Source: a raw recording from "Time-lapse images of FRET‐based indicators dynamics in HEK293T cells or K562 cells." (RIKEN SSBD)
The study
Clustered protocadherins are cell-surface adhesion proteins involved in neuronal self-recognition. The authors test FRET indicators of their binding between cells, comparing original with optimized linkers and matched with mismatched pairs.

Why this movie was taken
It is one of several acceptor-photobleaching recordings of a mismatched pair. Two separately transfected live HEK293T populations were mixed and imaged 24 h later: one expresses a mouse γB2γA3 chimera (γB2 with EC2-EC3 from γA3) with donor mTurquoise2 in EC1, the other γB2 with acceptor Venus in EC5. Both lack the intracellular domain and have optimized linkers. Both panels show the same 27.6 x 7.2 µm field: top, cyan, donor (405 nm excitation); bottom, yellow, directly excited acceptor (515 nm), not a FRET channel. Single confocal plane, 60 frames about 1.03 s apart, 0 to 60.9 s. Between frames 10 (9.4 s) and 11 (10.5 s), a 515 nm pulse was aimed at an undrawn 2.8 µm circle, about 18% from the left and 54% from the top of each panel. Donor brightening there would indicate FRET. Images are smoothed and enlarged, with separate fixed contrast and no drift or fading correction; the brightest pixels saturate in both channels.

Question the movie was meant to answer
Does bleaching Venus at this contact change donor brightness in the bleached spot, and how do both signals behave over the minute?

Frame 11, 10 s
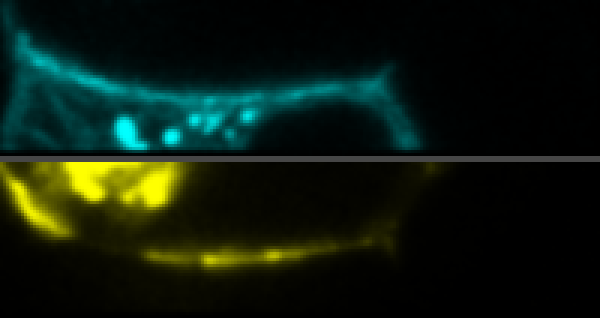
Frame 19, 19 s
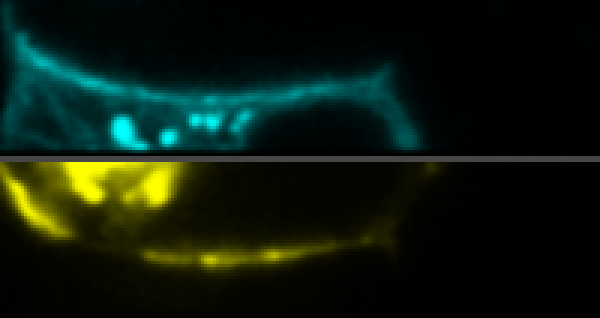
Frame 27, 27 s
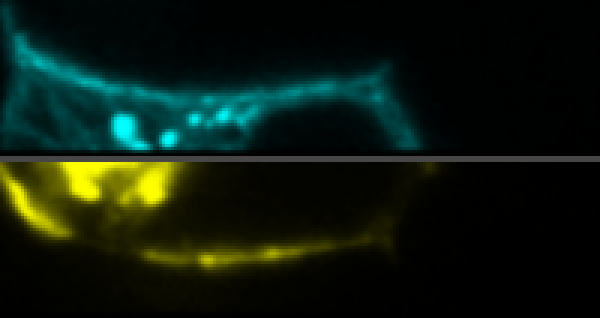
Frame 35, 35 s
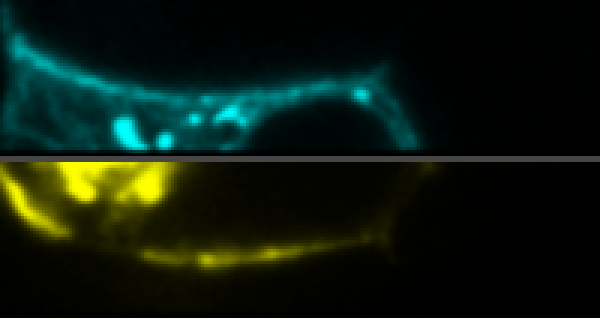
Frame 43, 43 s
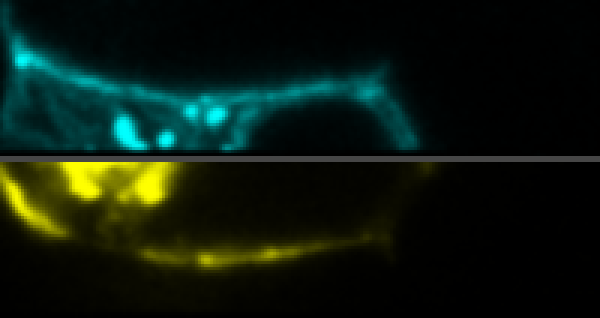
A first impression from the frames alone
Surface γB2 is almost immobile although it lacks its intracellular domain and shows no detectable trans pairing. Frames: the Venus gap keeps its length of about 3.7-3.8 µm and its distinct ends for about 50 s, while the facing donor never gains. Established: single-pass membrane proteins without a cytoplasmic anchor usually spread visibly over this time, and clustered protocadherins have cis interfaces. Inference: something other than tail anchoring or binding to this partner holds γB2, such as cis assembly, crowding in the cleft or overexpression. My notes say matched contacts do not refill either, which makes a cause independent of trans matching more likely. The mechanism is not shown.

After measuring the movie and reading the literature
Tailless γB2 protocadherin barely moves at cell contacts
In all six movies measured, a bleached patch of a tagged, tailless protocadherin on a cell contact regained only 1-14% of its signal in about 50 s; why the protein stays put was not tested.

The tests that would decide the cause cannot be run here: a bleach on free membrane, a cis mutant, and an unrelated Venus protein at the same contacts. What follows is therefore a firm observation with an open mechanism.

A bleached stretch of Venus γB2 at a cell contact stays dark. In the main movie the signal drops to about a tenth and, after correction for drift, background and fading, regains about 4% in 50 s. The gap narrows from 3.74 to 3.53 µm without its edges broadening. A diffusion model puts the coefficient below about 0.01 µm²/s; at 0.1 the centre would have refilled to more than half. Blur and my peak measure can only raise the gap signal, so processing did not create the lack of refill. Sensitivity rests on simulation, because no strongly mobile pool was available as a control.

All six movies measured, three mismatched and three matched, recover by only 1-14%. The exceptions deserve mention: one chimera pair reaches 14%, the bootstrap reaches 0.02 µm²/s in one movie, and some edges broaden in two.

The reader's interpretation holds only in part. The deleted tail cannot be the anchor. Absence of trans pairing is clean in just one of three mismatched movies: main gives +1.5 ± 1.5%, the others +9.5 ± 2.2% and +6.9 ± 1.2%, against +12 to +42% in matched ones. Drift contributes, and the paper's own formula gives less. In the two mismatched movies where a donor-free edge could be traced, Venus is about 9 and 18 times brighter at the contact, which suggests a contact-specific trap, perhaps hidden γB2-γB2 or weak heterophilic pairing. Against this, a donor-free arm in a chimera pair is almost as bright as its contact, and the edges may be out of focus.

Losing the tail is also less surprising than it looks: tailless γB4 forms an ordered zigzag at HEK contacts while the full-length protein does not (PMC11830823). Yet LI-cadherin moves at 0.124 µm²/s in HEK293 contacts (PMC3478510), and tailless E-cadherin is mostly mobile at other junctions (PMC4728362). Crowding, overexpression, temperature or pulse damage remain possible here.

The source paper plots Venus over time for matched pairs (Fig. 2d caption), but the passages read do not discuss mobility. I found no FRAP of a clustered protocadherin at contacts. I call it a reproducible by-product and a new case of a known kind.

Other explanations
Overlapping, so the figures need not add up to 100%.
1. Undetected γB2-γB2 (Venus cell to Venus cell) or weak heterophilic trans binding supplies the trap, about 25%. For: the enrichment, and donor steps of +9.5 ± 2.2% and +6.9 ± 1.2% in the other two mismatched movies. Against: no second Venus cell is resolved; by the paper's 10-frame formula those two give 1.8% and 5.4%, below matched 9.4-31%, and drift contributes.
2. General crowding, confinement in the cleft or membrane folds, or overexpression that would slow any protein, about 25%. For: similar in all six movies, and no unrelated-protein control. Against: LI-cadherin in HEK293 contacts has D = 0.124 µm²/s (PMC3478510), though in another laboratory.
3. Cis assembly of γB2 alone, independent of a trans partner, about 12%. For: known cis interfaces. Against: enrichment suggests the contact matters; no free-membrane bleach.
4. Recording cause: photodamage or cross-linking by the full-power pulse, a deep bleach column, low temperature, or depletion of the unbleached pool, about 15%. For: not excludable here. Against: vesicles move in main and bright unbleached flanks remain.

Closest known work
Nearest opened: PMC11830823 (passages): tailless γB4 forms an ordered zigzag at HEK contacts and full-length γB4 does not. Differs: electron tomography, matched protein, and no FRAP in the passages returned. What is left as new: a mobility measurement for tailless γB2 at contacts, including mismatched ones.
PMC8593154 (opened, passages): the source; same cells and assay, intensity traces for matched pairs, mobility not discussed.
PMC3478510 (opened, passages): LI-cadherin FRAP in HEK293 contacts, D = 0.124 µm²/s, full redistribution within minutes; same geometry, opposite result. It also cites slow or immobile E-cadherin (0.0007-0.036 µm²/s), so near-immobility of a cadherin at contacts is known.
PMC4728362 (opened, passages): tailless E-cadherin recovers at the rate of a non-functional mutant, with an immobile fraction of about 31-35%; differs from the near-total immobility here.
PMC6026700 (opened, passages): transferrin receptor FRAP for 60 s in HEK293T; no usable number taken.
PMC3847041 (opened; searched for FRAP, photobleach and mobil, no match).
PMC8901172, PMC5106212 (not opened, abstracts only): cPcdh cis/trans chains and interfaces.

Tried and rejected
Drift as the cause of a fixed gap: registration leaves recovery at about 4% in main.
Saturation hiding refill: the traced membrane of main is unsaturated and the gap floor is far below saturation.
Acquisition fading hiding refill: flank normalisation still gives 1-14%.
A mobile positive control in the data: the Venus tubule recovers weakly, and the haze inside the Venus cell of 190415_01 hardly recovers (11.9 to about 12.7), so neither is convincing.
Free-membrane mobility: no movie has a bleach on clearly uncontacted membrane. In 190415_03 the Venus arm left of the gap carries no donor (13.7 against 1219), but the bleach itself faces donor.
Searches for cPcdh FRAP found no such measurement; two more movies of the dataset were not opened because the limit was five.

